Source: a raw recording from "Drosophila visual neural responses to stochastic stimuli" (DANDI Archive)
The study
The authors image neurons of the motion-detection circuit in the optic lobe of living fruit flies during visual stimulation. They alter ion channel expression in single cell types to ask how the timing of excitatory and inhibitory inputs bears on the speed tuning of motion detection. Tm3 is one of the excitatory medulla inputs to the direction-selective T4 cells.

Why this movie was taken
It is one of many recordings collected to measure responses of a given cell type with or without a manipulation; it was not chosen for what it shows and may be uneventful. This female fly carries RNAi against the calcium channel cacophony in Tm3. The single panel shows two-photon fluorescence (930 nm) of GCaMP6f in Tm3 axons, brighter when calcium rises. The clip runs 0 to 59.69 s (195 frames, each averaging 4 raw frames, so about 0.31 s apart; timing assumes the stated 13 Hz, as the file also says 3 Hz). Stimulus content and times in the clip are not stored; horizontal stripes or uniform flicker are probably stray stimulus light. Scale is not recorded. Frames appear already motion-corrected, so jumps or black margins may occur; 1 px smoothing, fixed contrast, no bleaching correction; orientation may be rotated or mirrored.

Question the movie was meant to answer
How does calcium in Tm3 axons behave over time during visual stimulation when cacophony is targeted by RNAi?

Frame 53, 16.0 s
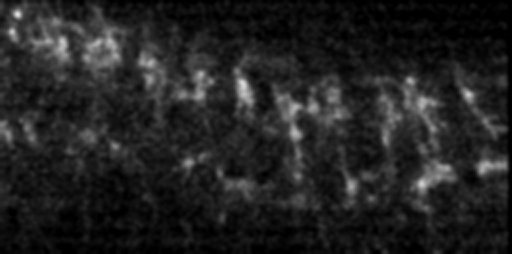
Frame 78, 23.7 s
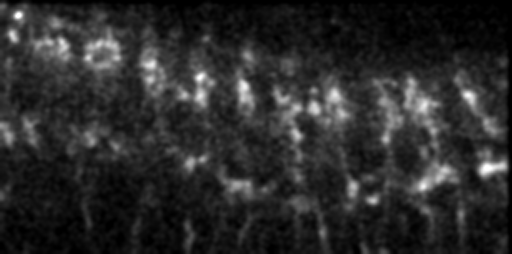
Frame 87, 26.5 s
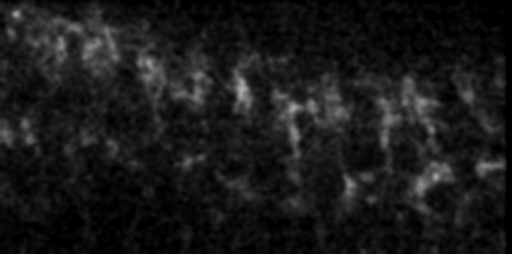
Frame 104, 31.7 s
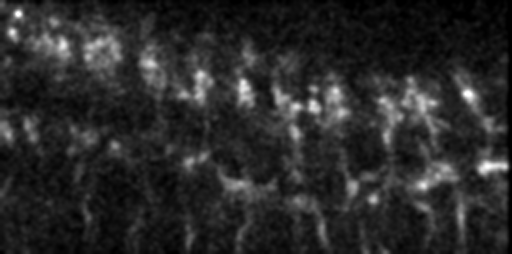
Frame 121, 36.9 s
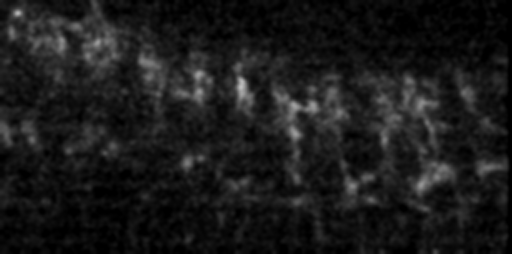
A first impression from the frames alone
Calcium hysteresis within Tm3: outer shafts lead on both the rise and the fall. Seen: at the start of rises (20.3 s, 30.5 s) the outer shafts are already visible while the M9/10 terminals are still near their floor. During falls (16.9, 26.5, 37.2 s) the terminals are as bright or brighter, yet the shafts are nearly gone. The same arbor brightness therefore goes with different shaft brightness depending on direction. A simple noise threshold for thin, dim shafts cannot give this, because it would treat rise and fall alike. Established: thin neurites load and clear calcium faster because of their surface-to-volume ratio. Inference: Tm3 compartments may filter one input with different time constants, so the calcium that controls release onto T4 would be slower than calcium in the outer neurite. Channels or buffers left after Cacophony RNAi could exaggerate this. A stimulus-locked focus shift is the main rival.

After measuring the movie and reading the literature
Outer Tm3 shafts lose calcium before inner terminals
In one fly's Tm3 neurons, calcium in the outer shafts is almost gone about 0.6 s after each of six responses begins to fall, while most inner terminals stay bright a second or so longer.

Three tests this claim needs could not be run: a calcium-insensitive label, raw 13 Hz frames, and enough control shafts. One other fly of the same genotype came out against it.

Tm3 neurons carry signals from outer medulla layers to T4 cells in the inner ones. The first reader saw outer shafts lead terminals when calcium rises and when it falls. The fall is plain: in six of six cycles the shafts are nearly at baseline about 0.6 s after the fall begins, while terminals keep roughly half their signal. At matched middle terminal brightness, shafts stand at 0.51 on rises and 0.10 on falls. Twelve of thirteen automatically found outer pieces show this direction. The rise lead is small, rests on one to four frames per cycle, and is not clear at 30.5 s.

A threshold or fixed indicator curve cannot give such a loop. Stray light was subtracted and the residual is shaft-shaped. Inside bright epochs the asymmetry favours the shaft in six of six, though the lead correlation itself is near zero, against -0.38 for lag. That argues against a focus shift at light offset without excluding one. Averaging four frames blurs timing but treats all rows alike; a single plane leaves focus open.

Outer lead recurs in three of five other flies, one cacophony and two slowpoke; it fails in another cacophony fly (6/17), and the control has two usable pieces. RNAi against cacophony is therefore not needed, and whether it exaggerates the lead is untested.

The reader's explanation was that thin neurites clear calcium faster. In this movie six of eight inner neurites that look as thin are as slow as terminals or slower, and automatic segmentation agrees (one of seven leads). But inner neurites lead in two other flies (3/3 and 6/8), some upper-band spots fall nearly as fast as shafts, and true calibre is unknown. Size may matter; it does not account for this movie alone. A border near M5 is possible, seen as a pair in this fly and one other. Calcium entry, buffering, indicator saturation and a second cell type in the driver line are all untested, and so is any effect on release onto T4.

The nearest paper I opened is a review giving the general principle that compartments differ in calcium decay. What is left is the pattern in Tm3. The source paper could not be opened, nor could a 2016 Cell paper that I recall as closest, so priority is uncertain. This is a clear within-fly effect of a known kind, with an open cause.

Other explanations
1. Small size (surface-to-volume) alone, about 20%. Needs true neurite calibre, not available. Against: in the main movie 6/8 hand-drawn and 6/7 automatic inner neurites that look as thin are slow. For: in other3 (3/3) and other4 (6/8) inner neurites lead too; apparent width may be set by optics and smoothing; inner neurites may get calcium from adjoining arbors.

2. Stimulus-locked focus or lateral shift, about 10%. Needs a calcium-insensitive label, not available. For: about 1 px lateral offset between rise and fall frames. Against: upper-band images match (r 0.965) while the outer zone differs more (0.882); the ON-epoch asymmetry; other flies.

3. Stray light, about 3%: dark corner rises 101 to 161 units, but was subtracted locally and the residual is shaft-shaped.

4. Threshold or static indicator nonlinearity, under 10% alone: cannot give two shaft values at one terminal value. Slower indicator unbinding at higher calcium can contribute.

5. Cacophony RNAi: not needed, as outer lead occurs in two slowpoke-RNAi flies. Exaggeration untested.

6. Shafts from another, faster cell type in the driver line: not excluded.

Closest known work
Nearest opened: PMC6664352 (passages), a calcium review. Same: kinetics differ between compartments; larger volume slows decay (soma against dendrite), and terminals have larger calcium signals than flanking axon. Different: not Tm3. Left as new: a fast-outer, slow-inner pattern in Tm3 that does not simply follow apparent thickness, in the main movie and one other.

Nearest overall, not opened: Yang et al. 2016, Cell, subcellular voltage and calcium in fly visual neurons (from memory; PMC5606228 failed; cited in PMC7069908 for voltage sensing). It may already contain this.

PMC7069908 (passages): Tm3 as fast band-pass T4 input; no comparison along the cell in passages read.
PMC6079023 (passages): Mi1 calcium in one ROI over layers 8-10; GCaMP6f koff 2.32 per s, so the sensor limits kinetics.
PMC7655108 (passages) and PMC13643278 (passages): uneven receptor or channel placement; no Tm3 kinetics found.
PMC8396179 (passages): a review of fluorescent proteins, nothing relevant found.

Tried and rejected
- Low-pass tau as a replication measure: rejected, since noisy traces gain from smoothing (terminal pairs give 0.1-0.2 s in most movies). Lag asymmetry used instead.
- Pixel lead/lag map: other2 dominated by differences between columns.
- Hand-drawn segments in other2: inner -0.02, outer +0.045, with nearest column +0.005, so no support.
- Box traces in control and slo flies: too noisy by eye.
- My earlier claim that all inner neurites are slow with no overlap: narrowed to 6/8 after recounting, and tested automatically in all movies.
- Averaging and excerpting: four-frame averaging blurs timing to 0.31 s and may hide a rise lead, but averages all rows alike and cannot itself make a six-cycle loop. Row scan delay is under 77 ms. Clipping is slight (0.02% saturated, 2.7% black). A single plane, not a projection, leaves focus open. One minute of a longer recording was seen.

